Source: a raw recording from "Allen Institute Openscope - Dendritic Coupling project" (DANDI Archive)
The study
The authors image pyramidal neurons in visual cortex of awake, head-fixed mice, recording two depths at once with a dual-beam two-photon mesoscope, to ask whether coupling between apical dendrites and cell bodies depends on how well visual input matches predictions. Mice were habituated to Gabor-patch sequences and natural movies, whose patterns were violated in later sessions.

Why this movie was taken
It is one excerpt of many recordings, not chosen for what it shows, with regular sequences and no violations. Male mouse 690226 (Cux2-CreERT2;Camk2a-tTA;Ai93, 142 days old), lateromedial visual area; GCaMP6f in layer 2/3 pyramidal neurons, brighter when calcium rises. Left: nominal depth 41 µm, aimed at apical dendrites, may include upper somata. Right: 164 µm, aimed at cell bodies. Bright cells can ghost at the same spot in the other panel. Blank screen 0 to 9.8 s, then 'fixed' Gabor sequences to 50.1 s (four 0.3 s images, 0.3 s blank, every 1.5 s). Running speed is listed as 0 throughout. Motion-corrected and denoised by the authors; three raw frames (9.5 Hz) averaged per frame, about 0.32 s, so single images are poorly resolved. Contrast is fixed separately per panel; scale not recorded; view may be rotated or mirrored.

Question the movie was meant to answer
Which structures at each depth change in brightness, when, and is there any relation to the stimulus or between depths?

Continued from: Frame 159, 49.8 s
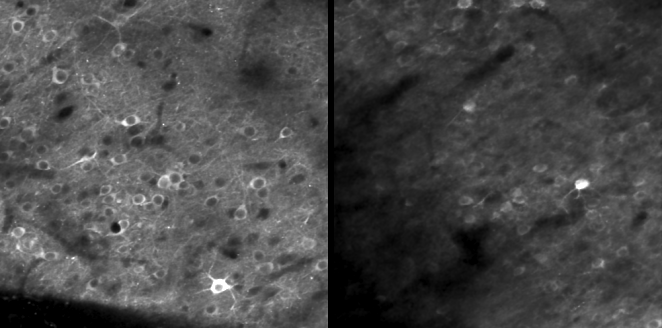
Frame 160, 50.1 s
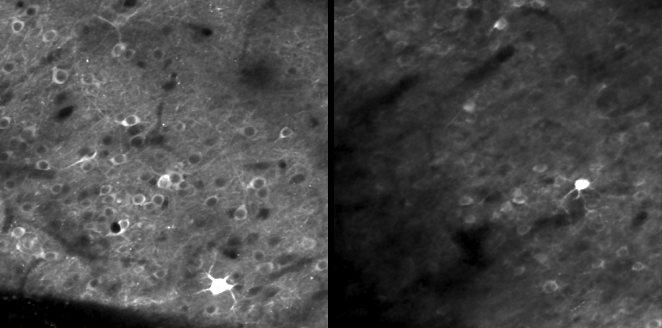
The two neurons that fired together by 49.8 s are still gaining calcium, so their bursts probably continued for at least another frame. In the deep cell, finer branches farther from the soma become visible, as expected if repeated spikes load its probably basal dendrites. The shallow soma brightens until it saturates the display and its nucleus disappears, while its radiating dendrites stay lit. The faint ring at nearly the same spot in the deep plane strengthens with it and keeps a dark centre. This is probably a ghost of the shallow cell, showing that its nucleus still excludes indicator.

Elsewhere, a deep soma near the field edge flares with a short process as a neighbour dims, and one soma in a shallow group brightens. These rises fall near the sequence's end, so late visual drive remains possible. Across this excerpt, however, somatic rises fall at all phases of the 1.5 s sequence and are about as frequent on the blank screen, so no stimulus locking is established, nor is coupling between dendrites and somata.

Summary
Layer 2/3 pyramidal neurons combine synaptic input and fire sparsely. GCaMP6f reports the resulting calcium and outlasts the spikes, so a flare marks a recent burst and prolonged brightness marks probable repeated firing. On the blank screen (0 to 9.8 s), deep somata already took turns firing, shallow dendrite stretches flashed near 2.2 and 9.8 s, and several cells at both depths rose together at about 9.5 s, just before the first stimulus. After Gabor sequences began, cells kept taking turns at nearly the same overall rate, without a synchronized population response.

Some cells returned repeatedly. One deep neuron burst on the blank screen (4.1, 6.0 s) and then around 19.2, 27.1, 33.4, 37.8, 42.5, 45.4 and 49.8 to 50.1 s, with calcium in its proximal, probably basal, dendrites in the strong bursts. One shallow neuron fired a bout from about 20.5 to 24.9 s, flared at 37.8 s, fired a longer bout from about 40.3 to 43.5 s, and burst again at 49.8 to 50.1 s, its dendrites filling as expected if spikes back-propagate. When deep bouts ended, dendrites lost half their signal in about 0.3 to 0.5 s, sooner than the soma at about 0.8 to 0.9 s. In the bright shallow neuron, soma and dendrites fell nearly together; its soma only seemed to last longer because the display saturated.

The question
The movie answers this partly. Activity is clear: deep somata with proximal processes (16.4, 33.4, 42.5 s), shallow somata with dendrites (26.2, 42.5, 50.1 s), and brief fine strands at both depths (26.8 to 27.1, 42.9 to 43.5 s). The shallow plane contains many somata, so its signals are not purely apical.

A stimulus relation is not established. Somatic rises were about as frequent on the blank screen and were spread evenly over the 1.5 s sequence; locking of about a fifth to a third of deep events would have been noticeable. Individual selective cells could still be hidden in so short an excerpt.

The clearest relation between depths is in fine strings, not in somata: a beaded shallow string and separate deep puncta lit together three times. The recurrent deep and shallow neurons overlapped at 37.8, 42.5 and 49.8 s, but the shallow one did not burst with the deep one's other bursts, and over the whole excerpt they are related no better than chance. No dendrite is traced to a soma below. Matching deep rings under the brightest shallow neuron (42.5, 50.1 s) are probably ghosts, since many bright cells leave a signal of a few percent at the same spot in the other plane. Dendrite-soma coupling remains unanswered.

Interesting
1. The shallow beaded string and deep puncta brightened together at 4.4 to 4.7, 26.8 to 27.1 and 42.9 to 43.5 s (correlation about 0.9) and were not at the same spot, so they are not ghosts. They could be branches of one axon or commonly driven axons. I am confident of the joint activity, less so of their identity. The overlap of other strands at 19.9 to 20.5 s did not repeat and may be chance. Trace sparsely labelled axons through a volume.

2. One set of shallow dendrite stretches and puncta flashed together at 2.2, 9.8, 20.2, 23.0 and 35.3 s, twice starting on the blank screen, without a visible parent soma. In layer 5 cells, branches of one apical tuft are active together in the same way (PMC6974354), so these may be one tuft whose soma lies outside both planes. Confidence is moderate. Follow the branches down in an image stack.

3. The recurrent deep neuron's bursts began about 0.6 to 1.0 s after sequence onset in six of seven cases after 9.8 s. It might prefer a later Gabor image, responding in few of roughly 27 sequences. Confidence is low, since it was picked afterwards, one burst came at about 0.3 s, and it also fired without a stimulus. Average all repeats, then reorder or omit the late images.

